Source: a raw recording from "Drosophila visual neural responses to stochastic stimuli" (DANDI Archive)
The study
Two-photon imaging of the optic lobe in living flies shown visual stimuli. T4 (light edges) and T5 (dark edges) cells are direction-selective; T4 receives excitation from Mi1 and Tm3 and inhibition from Mi4 and CT1. Ion channel expression was altered in single cell types to ask how input timing affects the speed tuning of motion detection.

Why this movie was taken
One of many recordings across genotypes; not selected for what it shows. This female carries RNAi against the potassium channel slowpoke in Tm3. T4 and T5 express GCaMP6f (brighter when calcium rises; 930 nm excitation). Left: fluorescence, fixed contrast. Right: dF/F against each pixel's 25th percentile in the clip, -38.8% (black) to +478.7% (white), dim pixels damped. It covers 0 to 59.69 s, the first 780 of 12762 raw frames, 4 averaged per frame (about 0.31 s, assuming 13 Hz; the series header says 3 Hz). Smoothed 1 px, enlarged 2x; scale not recorded, orientation uncertain. Frames appear already motion-corrected, so black margins and jumps may occur. Stripes or uniform flicker are probably stray stimulus light. Stimulus type and times are not stored.

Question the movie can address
Does T4/T5 calcium signal change during this minute, and if so where and when?

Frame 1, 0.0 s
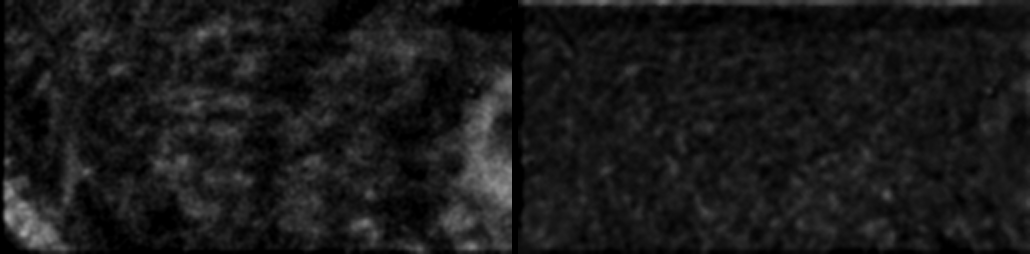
T4 and T5 neurons, the fly's first direction-selective motion detectors, are near baseline here. From other work, each compares light signals from neighbouring points in visual space: T4 gets fast excitation from Mi1 and Tm3 and inhibition from Mi4 and CT1 on its dendrites in the medulla, while T5 does the equivalent for dark edges in the lobula. Their axons end in the lobula plate, in four layers, each for one direction of motion. GCaMP6f reports calcium entering these cells when they depolarise. Here Tm3 carries RNAi against slowpoke, a calcium-activated potassium channel that helps membranes repolarise, so knockdown could change the timing of one T4 input. T5 does not receive that input directly. One animal without a control cannot show that effect, but can show when the cells respond.

At this moment resting GCaMP6f outlines faint, patchy neurites, probably T4/T5 arbors, with brighter tissue at two edges that could be denser neurites or cell bodies. Relative to each pixel's quiet level, dF/F is low and finely speckled throughout, including in the close-up, with no group of terminals standing out. The cells are therefore either unstimulated or not driven strongly enough to detect.

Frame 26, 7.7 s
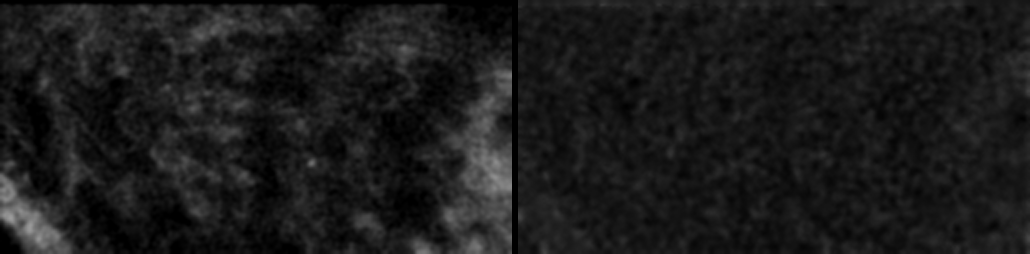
T4 and T5 stay near baseline through these 7.7 s, with no sustained or spreading calcium rise in any group of neurites. The patchy arbors keep their resting GCaMP6f signal, and dF/F ends as low and even as it began. There is one weak, scattered lift: it starts abruptly at 0.3 s, shows as specks among the arbors and along the margins of the brighter tissue, and fades over about 3 to 4 s. The tissue sits slightly sideways during the first seconds, and the changes follow tissue borders, so a small movement of the brain explains much of it. A similar small lift opens several other recordings of this study, so a start-up change in screen or laser light, or a weak response to it, may add to it.

In other work, T4 and T5 hardly respond to full-field flashes [PMC13211874], since their inputs must arrive in the right sequence to drive them strongly. This silence therefore probably means no effective motion stimulus was being shown here. It also gives no sign that slowpoke knockdown in Tm3 makes T4 strongly active at rest, but the knockdown's effect on input timing remains untested until the cells respond.

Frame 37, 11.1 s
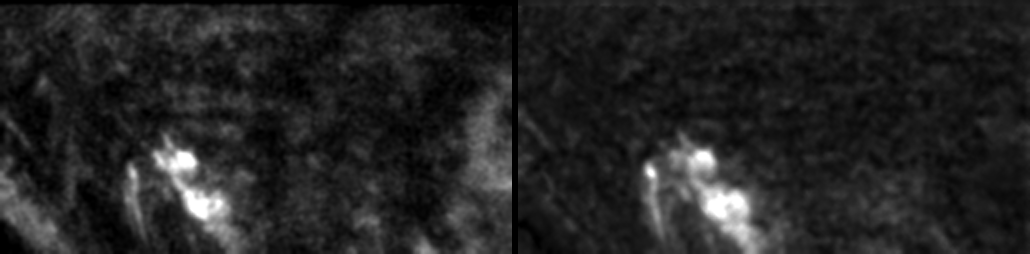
A wave of calcium is beginning in T4/T5 neurites, the first clear response of this minute. Everything is at baseline at 10.5 s. At 10.8 s a group of swellings becomes strongly active at the lower edge, and by 11.1 s the active zone has moved inward: two swollen, lobed parts are near the top of the dF/F range, with fainter branches and a thin process beside them. The swellings are probably axon terminals and the thin process an axon or connecting neurite. A little earlier, at about 8.3 to 9.8 s, faint spots and processes on the same side brighten weakly.

Nearly all other arbors stay quiet, so this is not a field-wide flash. The resting tissue stays in register to within about 1% of the field's height, far less than the active zone has already moved. Because these cells map visual space column by column, a moving edge probably depolarised a few neighbours, opening voltage-gated calcium channels. Other flies of this study, including a control without the knockdown, respond at the same time, which points to a shared stimulus. One onset cannot reveal any effect of slowpoke knockdown on timing.

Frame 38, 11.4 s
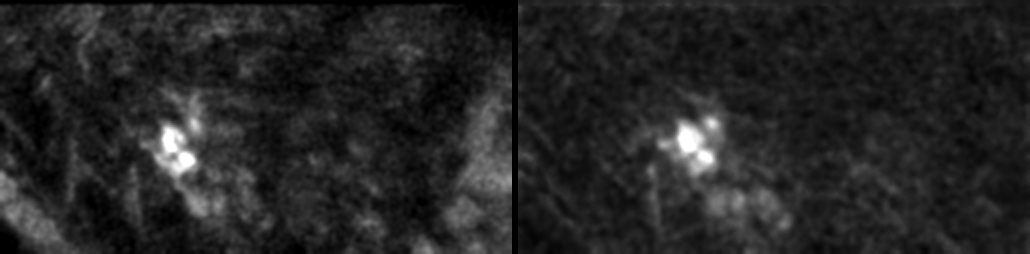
Activity has moved on to neighbouring T4/T5 neurites. In about 0.3 s the lower swelling and the thin process fall from strong dF/F to a faint remnant, while part of the upper swelling stays bright and two compact spots that were dim at 11.1 s light up just beyond it. The spots are probably separate terminals of different cells.

Because T4/T5 terminals map visual space, a moving edge would depolarise neighbouring columns in turn, with calcium being cleared behind it while new terminals fill. The active zone has now advanced from the lower edge in three successive samples. The lower swelling keeps only about 40% of its signal or less, a drop that GCaMP6f can plausibly follow: in other neurons its fluorescence halves within a few hundred milliseconds [PMC5138832]. Resting arbors and border tissue stay almost exactly in place, so sideways movement cannot carry the signal. A small shift in depth could still sharpen some faint processes. The rest of the arbors stay quiet, so the response remains local. It still says nothing about slowpoke.

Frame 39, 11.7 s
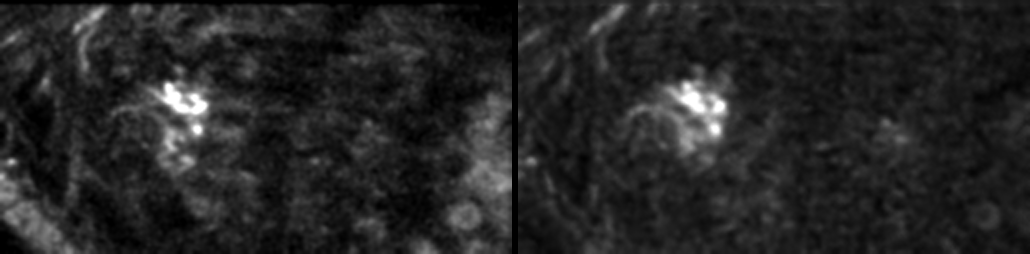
The calcium wave travels on through T4/T5 columns. In about 0.3 s the two brightest swellings give way to a beaded cluster just beyond them, with a curved, faint process leading in, probably the axon of a cell that has just been excited. The active zone keeps the same direction and nearly the same speed as in the last three samples. A steady advance like this is what a moving edge should produce in a retinotopic map.

Far from the cluster, a weaker patch in a second strip of arbors is active at the same level along the direction of travel, as if it viewed the same part of visual space. A curved fibre brightens near the tissue edge, and a ring-shaped profile sharpens in the opposite border tissue. The ring is probably a cell body, with GCaMP6f in the cytoplasm around a dark nucleus; it could be brightening with calcium or coming into focus. The resting tissue keeps its position, so any shift in depth is a minor addition to the response.

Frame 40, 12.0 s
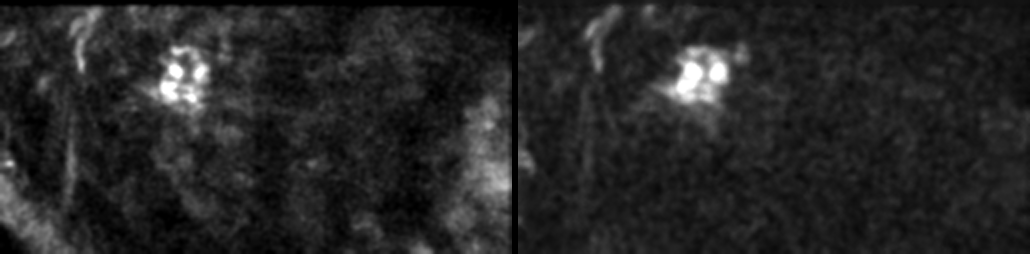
The next T4/T5 terminals along the path are now excited. In about 0.3 s the beaded cluster becomes a rosette of large, terminal-like swellings around darker gaps, with a short process tapering away. These swellings are probably the axon endings of several neighbouring columns, seen end-on or nearly so. The lower branches, active a moment ago, are fading, as expected if their calcium is being cleared after the edge has left their receptive fields.

A site in the rosette goes from baseline at 11.4 s to the top of the dF/F range at 12.0 s, while the surrounding arbors stay at rest. So each column is excited only briefly, and the excitation is confined to a band across the map. The ring-shaped cell body disappears and the long fibre sharpens, which allows a little movement in depth, but the resting arbors have not shifted. The surrounding cells show no matching rise, so this is motion crossing the field, not a field-wide flash.

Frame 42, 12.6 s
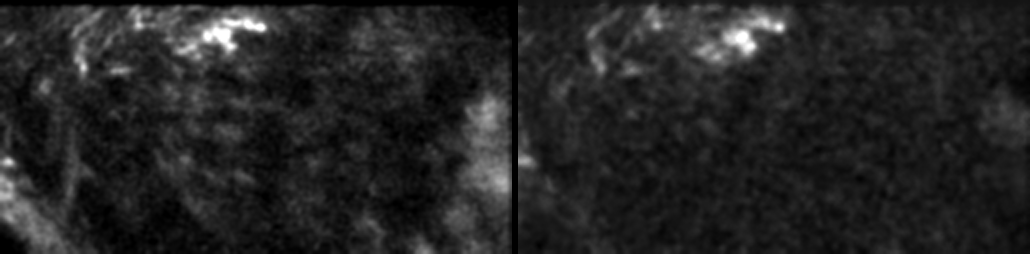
The T4/T5 wave reaches the upper edge, about 2 s after it began at the lower one. Within 0.3 s the rosette breaks into two elongated swellings further along, with weaker remnants behind. By 12.6 s the active zone is a slender, branched process with beaded tips, and the rosette's former site is back near baseline. Fine fibres beside the curved fibre brighten too, probably neurites of other cells serving the same part of visual space.

The whole sequence is one steady sweep along a narrow strip of terminals. Because T4/T5 columns keep the order of visual space, it is best read as a moving edge exciting each column in turn. The strip is probably one lobula plate layer, since each layer receives terminals tuned to one direction of motion [PMC5997761]. The background lifts modestly while the wave passes, and much more strongly in several other flies at the same time. If that is stray light from a brightening screen, the edge was probably light, which would make this a T4 response, the pathway fed by Tm3. The slowpoke knockdown has evidently not abolished it.

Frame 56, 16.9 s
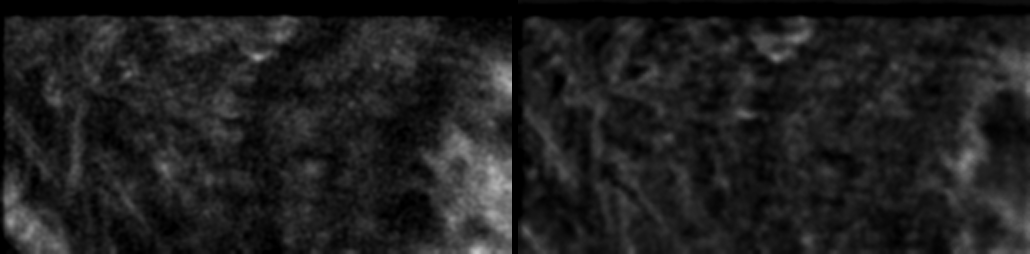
T4 and T5 return to rest after the sweep, stay quiet for about 3 s, and then the brain moves. By 13.2 s the last active processes at the upper edge have faded and the patchy arbors look as they did before, with only the curved fibre lingering until about 14 s. The cells have cleared their calcium within about a second of the edge passing, so the response leaves no lasting load.

From 14.2 to 16.3 s dF/F is even and low, which fits a stationary screen: in other work T4 and T5 hardly answer steady or full-field light [PMC13211874]. The background stays slightly raised, as if the screen had remained bright.

At 16.9 s thin, straight fibres, probably axon tracts or neurites, appear at one side, and a small cup-shaped profile appears near the upper edge. The opposite border tissue gains a bright rim beside a darkened patch and the whole field shifts slightly, as expected when tissue moves, not when cells depolarise. This is what brain movement looks like in this fly, perhaps from muscle contraction, and it differs from the orderly advance of the sweep.

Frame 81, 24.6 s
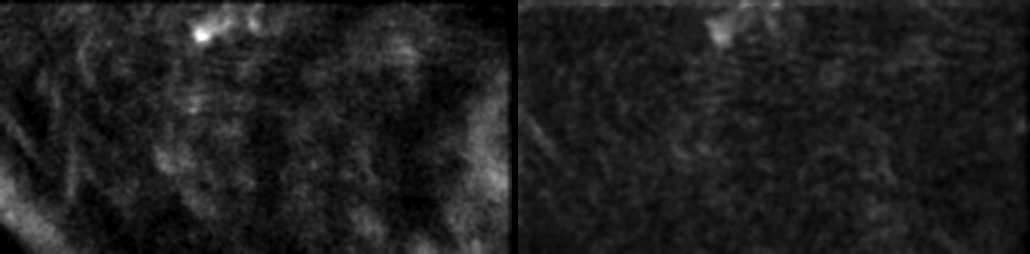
A second, weaker wave crosses the T4/T5 arbors in the same direction as the first. The thin fibres and cup-shaped profile are gone by 18.2 s and dF/F stays flat to 20.0 s. A brief movement at 20.6 s again gives the border its bright rim. From 22.2 to 22.8 s two straight fibres brighten without that rim, probably axons carrying activity. At 23.1 s a cluster of terminal-like swellings lights in the lower part of the field. Activity then steps inward at 23.4, 23.7 and 24.0 s, and by 24.6 s it is at the upper edge while the first cluster is near baseline.

This takes about 1.5 s, at nearly the same speed and along the same strip as the wave at 11 to 12.6 s, so the same layer of direction-tuned terminals is probably excited in turn. dF/F peaks at about 360%, below the first wave, which ran off the scale. Three other flies show activity at this time, two of them with a clear advance, while their stray screen light falls. The edge was therefore probably dark, and these cells probably T5, which do not receive Tm3 input.

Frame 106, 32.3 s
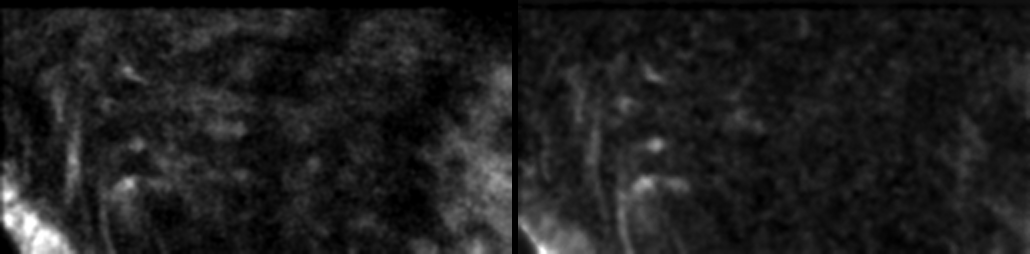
T4 and T5 fall quiet after the second wave, then several neurites on one side brighten together from 32.0 s. The last activity at the upper edge is gone by 25.5 s. Single straight fibres, probably axons, glow weakly until about 27 s. The optic lobe shifts visibly at 28.3 s and returns, and dF/F is flat from 29 to 31.4 s, so the cells hold no lasting calcium load.

At 32.0 to 32.3 s a hooked process with a terminal-like swelling, several compact spots and a long fibre visible throughout brighten, and the adjacent border tissue turns bright and lumpy, like a group of cell bodies. The tissue is still in register when this begins, so calcium entry is likelier than a wholesale shift. By 32.3 s the opposite border begins to change, so some movement probably joins in. Faint signals at the same places were present at about 8.3 to 9.5 s, shortly before the first wave, so this may be a recurring early response. The central arbors barely change, so no sweep has begun in them yet.

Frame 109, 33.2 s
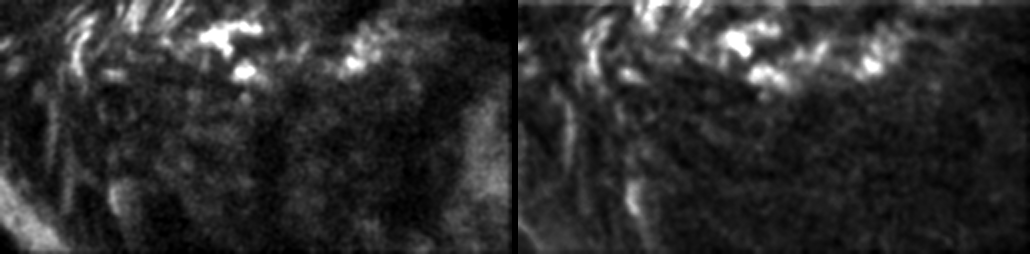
A new T4/T5 wave starts, this time from the upper edge. By 32.9 s a bundle of slanting fibres, probably axons, is bright there, with a separate beaded cluster further along the edge. Within the next 0.3 s large, terminal-like swellings light between them, making an irregular row across the arbors. A row like this is what an edge entering the visual field should produce, since it excites all the columns along its length together.

The beaded cluster hardly shifts from 32.9 to 33.2 s while its neighbours turn bright, as expected for terminals filling with calcium in place. The hooked process of 32.3 s changes form and both border tissues alter, and the field moves sideways slightly, by less than 1% of its width. Some brain movement therefore accompanies the response, but it is too small to place a row of swellings across the tissue. Most central arbors, further from the edge, are still at baseline.

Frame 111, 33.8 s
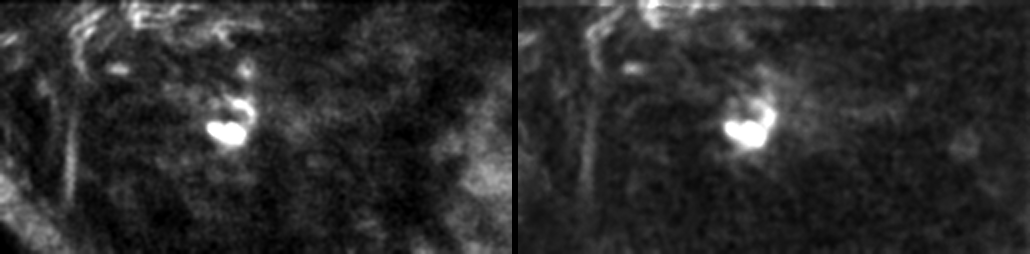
The T4/T5 wave moves inward from the upper edge. By 33.5 s the irregular row has become a beaded string of terminals running inward, and by 33.8 s most of the string has faded. One two-lobed swelling with a curved process, probably a terminal with its neurite, is very bright among the central arbors. That spot was near baseline at 33.2 s and is beyond the top of the scale at 33.8 s, while terminals passed earlier have lost their signal.

The tissue has settled back into register, and the long fibre, a compact spot and the curved fibre hold their places. So the bright zone is advancing through stationary tissue, as expected when an edge excites one column after another and calcium is cleared behind it. The fading takes only a few tenths of a second, within reach of GCaMP6f. The travel is opposite to that of the waves at 11 and 23 s. The surrounding T4/T5 arbors remain near baseline, so only a narrow band of columns is active at any moment.

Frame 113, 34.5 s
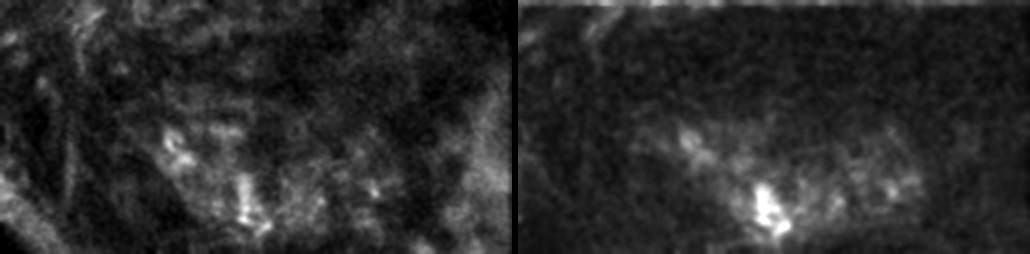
The T4/T5 wave now spans a broad central band. The two-lobed swelling of 33.8 s dims in place through 34.2 s and has lost most of its signal by 34.5 s. Meanwhile a short process and two beads deeper in the tissue, faint at 34.2 s, become very bright at nearly the same positions, as terminals filling with calcium would. Weaker patches on both sides also light, including a second strip of arbors that keeps step with the first. The active zone continues away from the upper edge.

The long fibre and both border tissues hold their places, so an edge crossing the eye is the best explanation. The brightest terminals lie in a strip beside the one used by the 11 and 23 s waves, displaced by roughly a tenth of the field's width over the middle of the tissue. From other work, each lobula plate layer receives T4/T5 terminals tuned to one direction, with opposite vertical directions in neighbouring layers 3 and 4 and opposite horizontal directions in layers 1 and 2 [PMC5997761]. Reversed motion exciting the neighbouring strip is what that map predicts. Any slowpoke effect remains unresolved.

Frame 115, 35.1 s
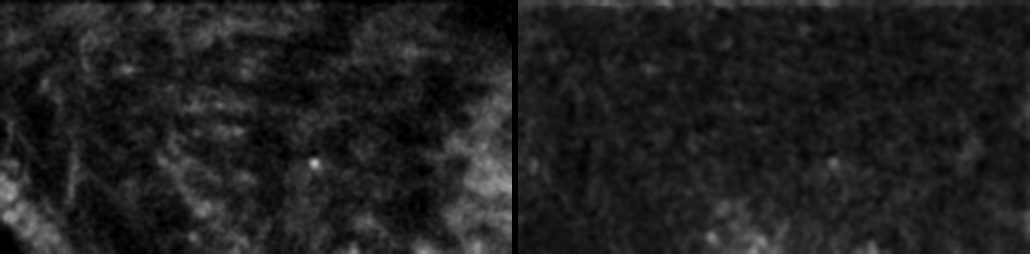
The T4/T5 wave sweeps through the remaining arbors and ends at the lower edge. By 34.8 s the very bright terminals have fallen to a weak remnant and the patches on one flank have faded. Neighbouring patches and a V-shaped process nearer the lower edge are now the most active. By 35.1 s only weak patches at that edge remain above baseline.

The dim arbors, long fibre and border tissue stay in place, so the cells have lost calcium, not left the plane. The crossing takes about 2 s, almost exactly as long as the 11 s wave took in the opposite direction, as expected if the same stimulus speed sets both. Such a sequence fits visual-space mapping, with each column excited briefly and then clearing its calcium.

Three other flies show the same reversed sweep at this time, while stray screen light rises. The edge was therefore probably light again and the response mainly T4. It is vigorous despite slowpoke knockdown in Tm3, but its timing within each cell cannot be judged against a control here.

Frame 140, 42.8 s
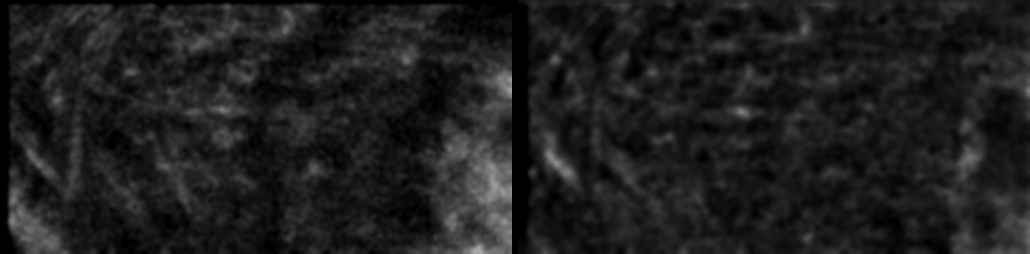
T4 and T5 fall back to quiet after the sweep, and no further wave crosses the arbors before 42.8 s. The activity at the lower edge is gone by 35.4 s. A looped process with beaded parts then appears at the upper edge, just as the border tissue gains a bright rim beside a darkened patch, so the loop probably entered the plane as the brain moved. At 36.9 to 37.2 s, however, that rim has largely gone and the loop is brighter still, together with a second cluster along the same edge and the long fibre. Some local calcium entry is therefore likely, but neighbouring columns do not follow in turn.

By 38.8 and 40.3 s dF/F is flat and the arbors look as they did at rest, so these cells show no lasting calcium load. The background stays slightly raised, as after the first light-edge wave, which fits a bright, stationary screen. Faint patches return at 41.5 s, and at 42.8 s a slanting fibre, probably an axon, sharpens beside the long fibre as the border rim reappears, which is another tissue movement. The slowpoke effect remains untested.

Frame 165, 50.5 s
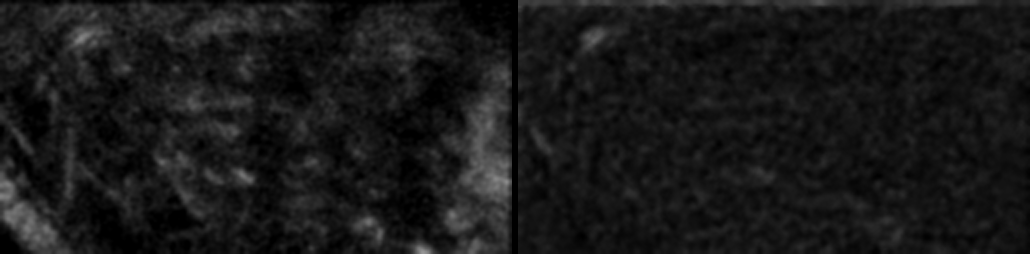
A fourth wave crosses the T4/T5 arbors, in the same order as the third. Activity is close to flat at 44.3 s. By 45.2 s patchy, terminal-like arbors brighten near the upper edge, and the active band then advances at 45.5, 45.8 and 46.2 s through two parallel strips. At 46.2 to 46.5 s a central pair of terminals, already visible at rest, brightens in place to about 360% and falls to near 50% by 46.8 s, when terminals near the lower edge are the most active. The resting tissue stays in register until then, so the columns are being excited in turn. The crossing again takes about 2 s, at the third wave's speed and mostly in the same strip.

This wave is weaker, and in other flies it comes as stray screen light falls, so it was probably a dark edge driving T5. The brain then moves at 47.1 to 47.4 s. As it returns, the central pair brightens again more weakly at 48.0 s, partly from refocusing. A streaked group near the upper edge is bright around 49 s and weakens by 50.5 s without spreading. Slowpoke's effect remains untested.

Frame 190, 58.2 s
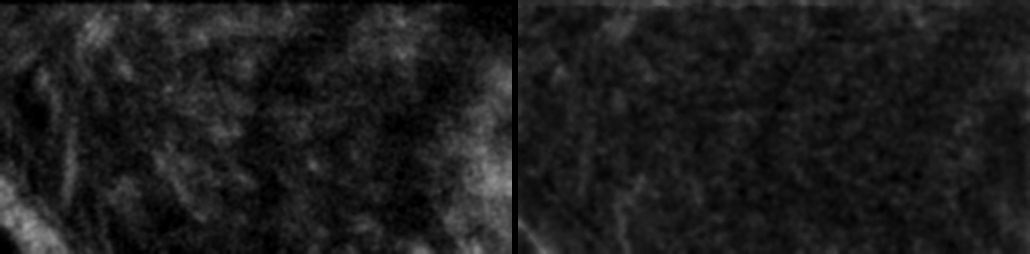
T4/T5 arbors return to quiet, then neurites on one side brighten together for about 1.5 s, and calcium entry probably contributes. dF/F is nearly flat at 51.7 and 52.6 s. Around 55 s one border broadens slightly, and at 56.3 s the optic lobe makes a small, clear movement.

From 56.3 s the long fibre brightens almost in place, along with the process above it, swellings near the upper edge and a hooked process, and the adjacent border tissue turns bright and lumpy, like cell bodies filling. The tissue is back in register by 56.6 s, yet the group stays bright until 57.8 s and is dimmer at 58.2 s. Movement alone would not outlast itself like this, so calcium probably rose and cleared in neurites already in view.

Much the same group lit at 32.3 s, and fainter signals appeared there at 8.3 to 9.5 s. A recurrence about every 24 s suggests a regular stimulus event, perhaps the moment when a light edge first enters the screen, though a startle-like movement of the fly could follow the same schedule. The central arbors remain quiet through 58.2 s. Slowpoke's effect remains untested.

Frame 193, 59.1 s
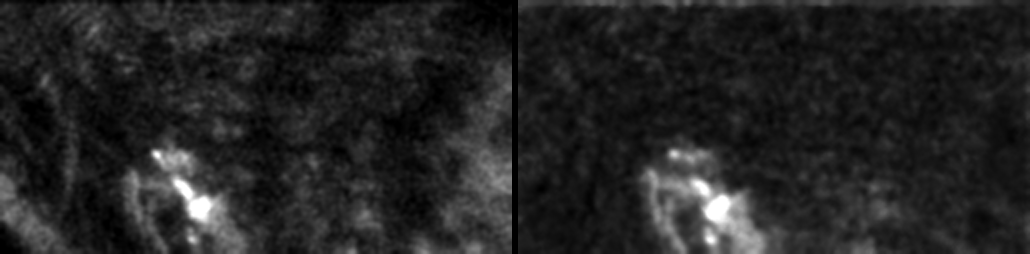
A fifth wave starts at the lower edge of the T4/T5 arbors and repeats the first. The cells are quiet at 58.5 s. At 58.8 s a thin process, small spots and a separate terminal-like spot farther along the edge light up. By 59.1 s a chain of swellings deeper in the tissue is very bright, with the thin process beside it.

The pattern at 59.1 s closely matches that at 11.1 s, 48 s earlier: the same swellings and process, in the same strip, at the same stage. Many of the same neurons are therefore probably being excited again, by the same edge moving in the same direction. Repetition this exact is hard to get from random brain movement. The long fibre and central arbors stay in register, so the cells are filling with calcium in place. The separate spot fades within 0.3 s as activity moves inward, a loss that GCaMP6f can plausibly report.

Travel is opposite to the waves at 33 and 45 s, which used a neighbouring strip. Slowpoke's effect on timing remains untested.

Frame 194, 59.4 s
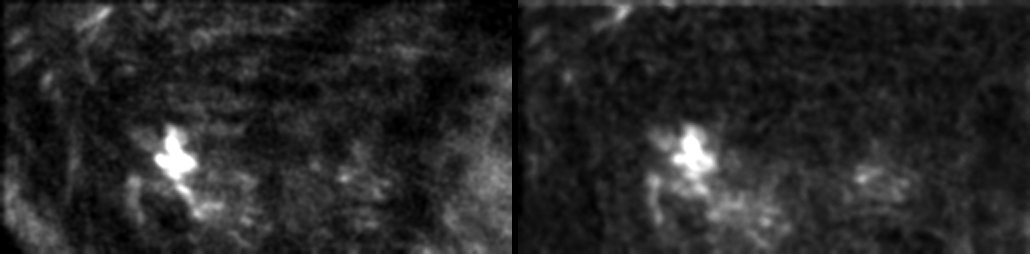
The T4/T5 wave advances inward, as it did at 11.4 s. In about 0.3 s the largest swelling of the chain falls to a weak remnant, while a cross-shaped cluster of terminal-like swellings becomes very bright just inward, joined to that remnant by a slanting process. The thin process persists, dimmer. A second strip of arbors farther along the lower edge brightens weakly at the same level, so columns viewing the same part of visual space respond together.

The remnant's loss of signal is what calcium clearance behind a moving edge should look like, and the resting arbors have hardly shifted. The picture again resembles the one 48 s earlier. The short fibre at the distant upper edge and the changes in the border tissue suggest that a little movement in depth, or weak activity there, accompanies the wave. Slowpoke's effect remains untested.

